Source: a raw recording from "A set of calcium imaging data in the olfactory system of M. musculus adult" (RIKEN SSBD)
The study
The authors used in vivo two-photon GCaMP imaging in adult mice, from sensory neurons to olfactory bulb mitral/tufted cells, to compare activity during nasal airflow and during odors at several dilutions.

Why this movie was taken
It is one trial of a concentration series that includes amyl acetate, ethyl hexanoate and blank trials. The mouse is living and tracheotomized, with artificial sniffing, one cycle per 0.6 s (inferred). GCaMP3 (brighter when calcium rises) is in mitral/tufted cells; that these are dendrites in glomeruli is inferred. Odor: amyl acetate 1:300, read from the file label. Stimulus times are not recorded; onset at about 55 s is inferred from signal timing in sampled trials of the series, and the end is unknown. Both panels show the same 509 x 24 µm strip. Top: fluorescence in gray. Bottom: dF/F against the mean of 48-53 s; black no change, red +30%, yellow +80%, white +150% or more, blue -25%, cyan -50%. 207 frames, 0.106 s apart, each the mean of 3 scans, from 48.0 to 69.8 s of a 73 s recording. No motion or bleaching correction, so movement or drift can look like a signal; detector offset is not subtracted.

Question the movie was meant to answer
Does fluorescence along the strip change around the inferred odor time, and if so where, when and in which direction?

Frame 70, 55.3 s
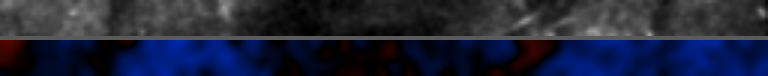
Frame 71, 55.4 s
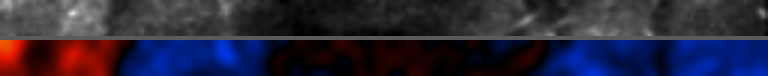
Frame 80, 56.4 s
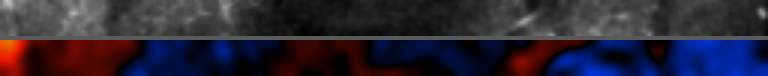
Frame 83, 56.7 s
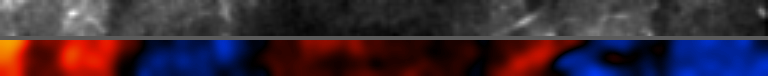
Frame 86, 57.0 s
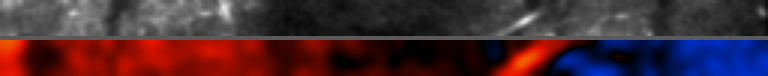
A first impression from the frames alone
One glomerulus is first held down for about two sniffs, then excited, and it starts later at the higher odor concentration. Seen: the neighbour is flat at about 12-15% low from 55.5 to 56.3 s while the end patch is already active. It nears baseline, then rises at 57.0 s and more strongly at 57.5 s. The notes report an earlier rise, near 56.1 s, in the 1:900 trial. Established: a higher concentration usually shortens response latency, so this order is reversed. Inference: at 1:300 the dendrites may first be suppressed, by lateral inhibition from better-matched glomeruli or by lower sensory release, until building receptor input overcomes it.

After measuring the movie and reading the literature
One glomerulus later at stronger odor, two trials
In one mouse, one patch of mitral/tufted cell dendrites was pushed below its resting level for two artificial sniffs of amyl acetate before it switched on, but for only one sniff at a three-fold weaker dose; this rests on one trial per dose, and the cause was not tested.

What cannot be tested comes first. There is one trial per dose in one mouse, no valve record, and no recording of sensory input. Repeatability and cause are open.

Mitral and tufted cells usually respond slightly sooner to stronger odor. The first reader saw one glomerular patch do the reverse, and in this pair of trials the pixels agree.

All patches pulse with a 0.599 s artificial sniff before odor. In amyl acetate 1:300 the end patch turns on at 55.34 s; in that sniff the neighbour drops below its lowest resting trough, with sniff means of -0.23, -0.22, +0.02, +0.35, +0.57. Resting cycles never do this: 0 of 57 across five movies fall below -0.10. At 1:900 the patch dips for one sniff, then rises (-0.13, +0.11, +0.43). Measured from the end patch, excitation is later at 1:300 in 6 of 6 sub-strips, by 0.60-0.64 s, in both panels. The end patch starts at the same sniff phase in both trials, so simple late arrival is unlikely.

The first-cycle dip appears in 4 of 4 odor trials counting this one, and in 0 of 1 blank; ethyl hexanoate holds the patch down without exciting it. Of 18 places dipping in either amyl acetate trial, 15 dip more at 1:300. More early suppression at the stronger dose is therefore seen. That it causes the delay is inferred, and earlier excitation could equally shorten the dip.

Several measurements weaken the claim. The delay is not unique to this patch: of 19 bins with measurable onsets, 11 are later at 1:300 at one threshold, and the weak ones change with threshold. The ethyl hexanoate pair shows no faster start at the higher dose, and a +0.5 threshold is reached later there, so a delivery or trial effect shared by both odors remains possible. The end patch is no larger at 1:300. Coarser averaging keeps the direction in 5 of 5 cases, but the difference grows to as much as 1.09 s. A delay of whole sniffs is expected from any sniff-locked drive.

Frame averaging, smoothing, movement and saturation do not explain a dip of several frames with opposite changes next to it. The excerpt does hide trial history, the most serious rival.

The nearest opened study is PMC8059884, where higher dose recruits slowly building input in weakly driven glomeruli and suppressed calcium nearly always follows suppressed glutamate. That favours the sensory side over purely bulbar inhibition, but this movie cannot decide. What is left as new is one patch, one dose pair: a longer dip and a later start at the higher dose. The likely source, Iwata et al. 2017, could not be opened; the file name suggests this trial is in Figure 6 or S6. Repeats with valve timing and glutamate imaging would settle it.

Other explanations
(1) Trial-to-trial variation, adaptation or history (about 30%). For: one trial per dose; P is still -9 and -17% at 64-69 s, so state carries over for seconds; file numbers may reflect order. Against: cycle means differ by far more than within-trial noise (SD about 0.03). Within-trial noise is excluded; variation between trials is not.
(2) Later or slower odor arrival, or a slower concentration rise, at 1:300 (about 13%). For: no valve record; some weak bins are also later; the ethyl hexanoate pair gives +0.5 later at 1:300. Against: E1 starts at the same sniff phase; bins x 72-96 differ by 0.03 s or less at gray thresholds, although x 96 is later by 0.69 s at colour +15%; the bright dendrite differs by -0.28 to +0.07 s; P itself falls in the first cycle.
(3) Wrong or swapped dilution labels (about 5%). For: labels inferred from file names; E1 not larger. Against: stronger suppression in most dipping bins, and a longer E1 tail (10.2 against 1.0%).
(4) Movement, focus, bleaching or display (about 2%). For: Aa900 moved at 53-55 s; the strip is 24 um wide and depth changes cannot be seen. Against: opposite-sign changes side by side, both panels agree, no dip in the blank.
(5) Odor suppression of sensory neurons or of their release: a version of the best explanation, not separable here from inhibition within the bulb.

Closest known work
Nearest: PMC8059884 (opened, passages read). Glutamate and calcium imaging on mitral/tufted dendrites: higher concentration recruits slowly increasing input over repeated inhalations in weakly responsive glomeruli; suppressed calcium is nearly always matched by suppressed glutamate; biphasic responses in 3.5% of pairs. Same: slow build-up, suppression, dose-dependent dynamics. Left as new: a dip that lasts one sniff longer, with a later onset, at higher dose, in 1 patch and 1 dose pair.
PMC11908152 (opened, passages read): non-monotonic dose responses of mitral/tufted glomeruli, including isoamyl acetate; suppression rises with excitation. Amplitude in a 1.2 s window, not onset by sniff.
PMC12236928 (opened, passages read): cells of later-activated glomeruli are mostly inhibited early; glomerular latency ranks can swap with concentration. Within-sniff times, not a one-sniff delay.
PMC4672005 (opened, passages read): lower concentration delays responses by a median of 2.9 ms, the opposite direction.
PMC3610170 and PMC3027679 (opened, passages read): the passages seen do not address this.
Not opened: Inagaki et al. 2020, odor inhibition of receptor neurons, seen only in a reference list.

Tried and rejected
Rejected: duplicate frames and saturation; movement as the cause; a resting trough mistaken for a dip (0 of 57 pre-odor cycles); gray scaling (colour panel agrees).
AVERAGING: each frame is the mean of 3 scans, the panels are smoothed and 48-69.8 s is an excerpt. Averaging 2 or 3 frames more keeps the sign in 5 of 5 cases, but the difference becomes 0.64, 1.04, 1.09, 0.70 and 0.79 s, so direction is robust and exact size is not. Averaging could blur a weak early transient but not create a dip of several frames. The excerpt hides earlier history.
CORRECTION: I first called the delay specific to P. A bin-by-bin scan does not support that for weak patches.
Also mixed: best shift between P traces is 0.6 s (error 0.151), but 1.2 s (0.193) and 0 s (0.222) are local minima because of the sniff rhythm. The dendrite is a weak control: it drifts before odor in both trials, and at 4 SD its onset is 1.10 against 1.54 s. Gray percentages assume display zero is signal zero.

